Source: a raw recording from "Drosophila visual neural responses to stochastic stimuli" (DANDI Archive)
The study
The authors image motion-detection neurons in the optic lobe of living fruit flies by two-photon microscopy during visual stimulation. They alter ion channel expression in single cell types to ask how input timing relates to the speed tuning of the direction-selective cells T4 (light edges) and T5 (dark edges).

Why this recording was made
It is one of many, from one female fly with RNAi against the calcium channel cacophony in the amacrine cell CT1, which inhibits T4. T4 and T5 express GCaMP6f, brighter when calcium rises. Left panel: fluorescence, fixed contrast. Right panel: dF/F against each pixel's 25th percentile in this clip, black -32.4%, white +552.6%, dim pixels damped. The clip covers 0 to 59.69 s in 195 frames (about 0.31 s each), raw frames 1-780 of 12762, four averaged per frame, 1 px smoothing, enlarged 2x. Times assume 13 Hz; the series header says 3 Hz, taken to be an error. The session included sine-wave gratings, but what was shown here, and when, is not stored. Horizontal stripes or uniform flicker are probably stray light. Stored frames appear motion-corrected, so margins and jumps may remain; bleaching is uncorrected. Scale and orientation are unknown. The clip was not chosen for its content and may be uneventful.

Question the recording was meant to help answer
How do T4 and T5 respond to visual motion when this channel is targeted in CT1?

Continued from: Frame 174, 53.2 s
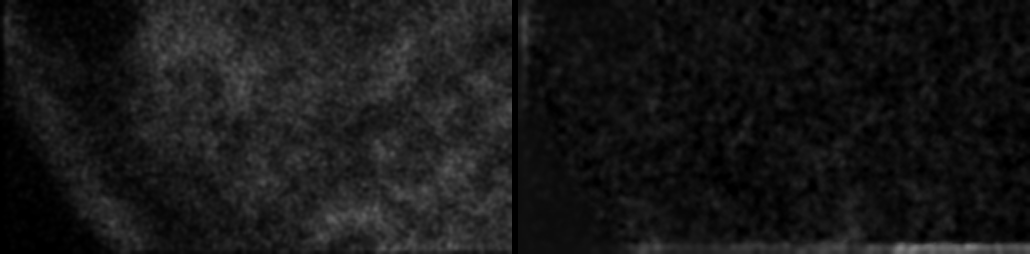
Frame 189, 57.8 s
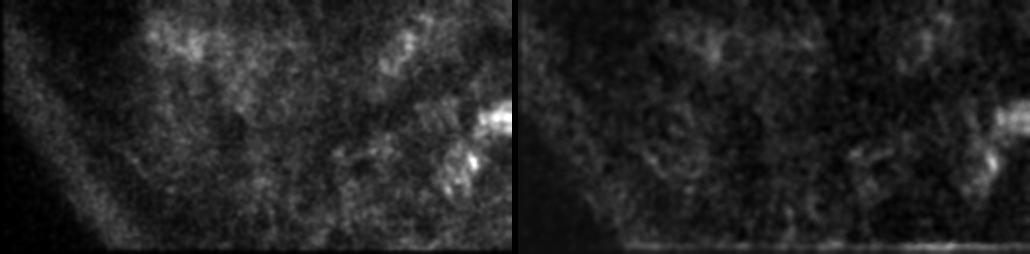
T4/T5 processes rest for about three seconds and are then recruited in widely separated places. Little rises above baseline through 56.3 s. From 56.6 to 57.2 s a thin, curved process crossing the dark gap and a small patch at its end have taken up modest calcium, and the outer strip brightens slightly. Because process and patch rise together, they may be the axon and terminal of the same few cells.

By 57.8 s these have dimmed, while a branched group at the margin far from the strip has gone from baseline to about 260% within 0.6 s. Weaker patches join it along the upper neuropil and just inward of the group. The set closely repeats the one active from about 9 to 11 s, in shape, place and order, with the beaded branch leading and the core at the field edge following. Such a repeat suggests that the same stimulus has returned. Other flies of this series, controls included, also tend to respond at both times.

The mottling elsewhere keeps its pattern, so this is calcium entry rather than a change of plane. The cells remain excitable after silence, but CT1's contribution is unresolved.

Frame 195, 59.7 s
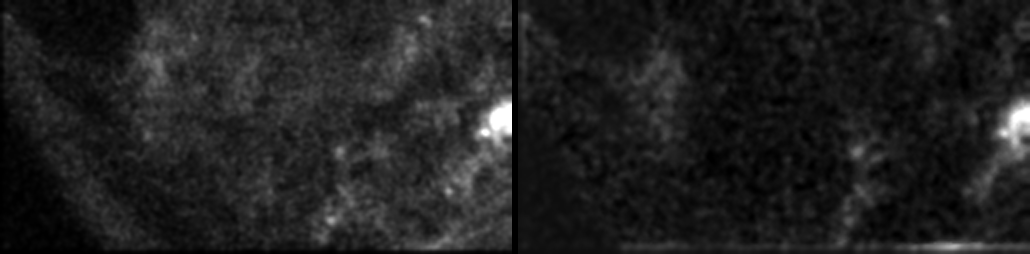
Calcium entry is concentrating in one part of the far-margin T4/T5 group while the processes recruited around it lose their drive. The core at the field edge stays active and reaches about 500% by 59.7 s, but its beaded branch dims from 58.8 s. Nearly two seconds of strong signal outlasts GCaMP6f's usual decay, so input to the core is probably sustained or repeated. The opposite trends within one group suggest separate cells or compartments, perhaps neighbouring columns.

The patch just inward of the group and a band above it brighten in place until about 59 s, then fade, as real calcium entry would. By 59.7 s the patch has given way to a thin chain of processes reaching the lower border, probably new recruitment. The core, branch and inward patch are the processes that responded from 9 to 11 s, again with the core outlasting the branch, which supports a repeated stimulus.

The clip ends mid-response. Other flies of this series respond at this time with or without the knockdown, so the response itself does not reveal CT1's contribution.

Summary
T4 and T5 neurons compare delayed signals from neighbouring points in the eye, and CT1, a GABAergic cell with one module per column, contacts the dendrites of both (PMC6338461). In this fly, four travelling responses, each lasting about two seconds, crossed the T4/T5 processes between periods of rest. At 11.1–13.2 s and 23.1–25.2 s activity moved from the margin facing the outer strip to the far side; at 33.5–35.7 s and 45.8–47.7 s it moved back the other way. The strip joined only the first and third, and its own activity reversed between them. Other processes stayed in place while active: a far-margin group at 9–11 s and again from 57.8 s, a branched neurite at 15.7–20.6 s and again at 34.8–38.2 s, and a gap-side group that built up to 40.6 s and tapered by 44.6 s. Five other flies of the series, three of them controls, show the same four sweeps at the same times (very weakly for two of them in one knockdown fly), so visual stimulation almost certainly drove them. The tissue jumped sideways near 22–23 and 34.2 s but otherwise held its place.

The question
Partly. With cacophony targeted in CT1, T4/T5 processes still respond strongly and locally, follow motion across neighbouring columns in two opposite directions, and return to near rest (1.5–8 and 52–56 s), with no obvious continuous bursting. Controls show the same sequence, so neither the strong nor the sustained responses can be credited to the knockdown. Direction selectivity of single processes, speed tuning and any effect of CT1 are not shown: the stimulus identity is not stored, T4 and T5 share one indicator, fields of view differ between flies, and knockdown strength is unknown. A raised resting calcium level would be hidden in dF/F.

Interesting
The outer strip rose to 172% and 305% in the first and third sweeps but stayed below 25% in the second and fourth. A fibre crossing the gap suggests that the strip is a dendritic layer, medulla M10 for T4 or lobula layer 1 for T5. The sweeps without it may then belong to the other cell class, driven by the opposite contrast. I am confident of the pattern, which is clear in four of the six flies, and moderately confident of this reading. Light and dark edges shown separately would test it.

The same processes returned: the branched neurite after about 19 s, and the far-margin group after about 49 s with the same internal order. This suggests a repeating stimulus sequence. Confidence is high for the identity of the processes, moderate for the cause; the rest of the recording could test it. If 3 Hz were the true rate, all durations would be about four times longer.

The sweeps without the strip were weaker relative to those with it in the three knockdown flies (ratios 0.67, 0.18 and 0.56) than in two of three controls (1.45, 0.99 and 0.57). Weaker CT1 inhibition could shift this balance, but the ranges overlap and the imaged planes differ. Confidence is low; matched planes and timed stimuli in more flies would test it.

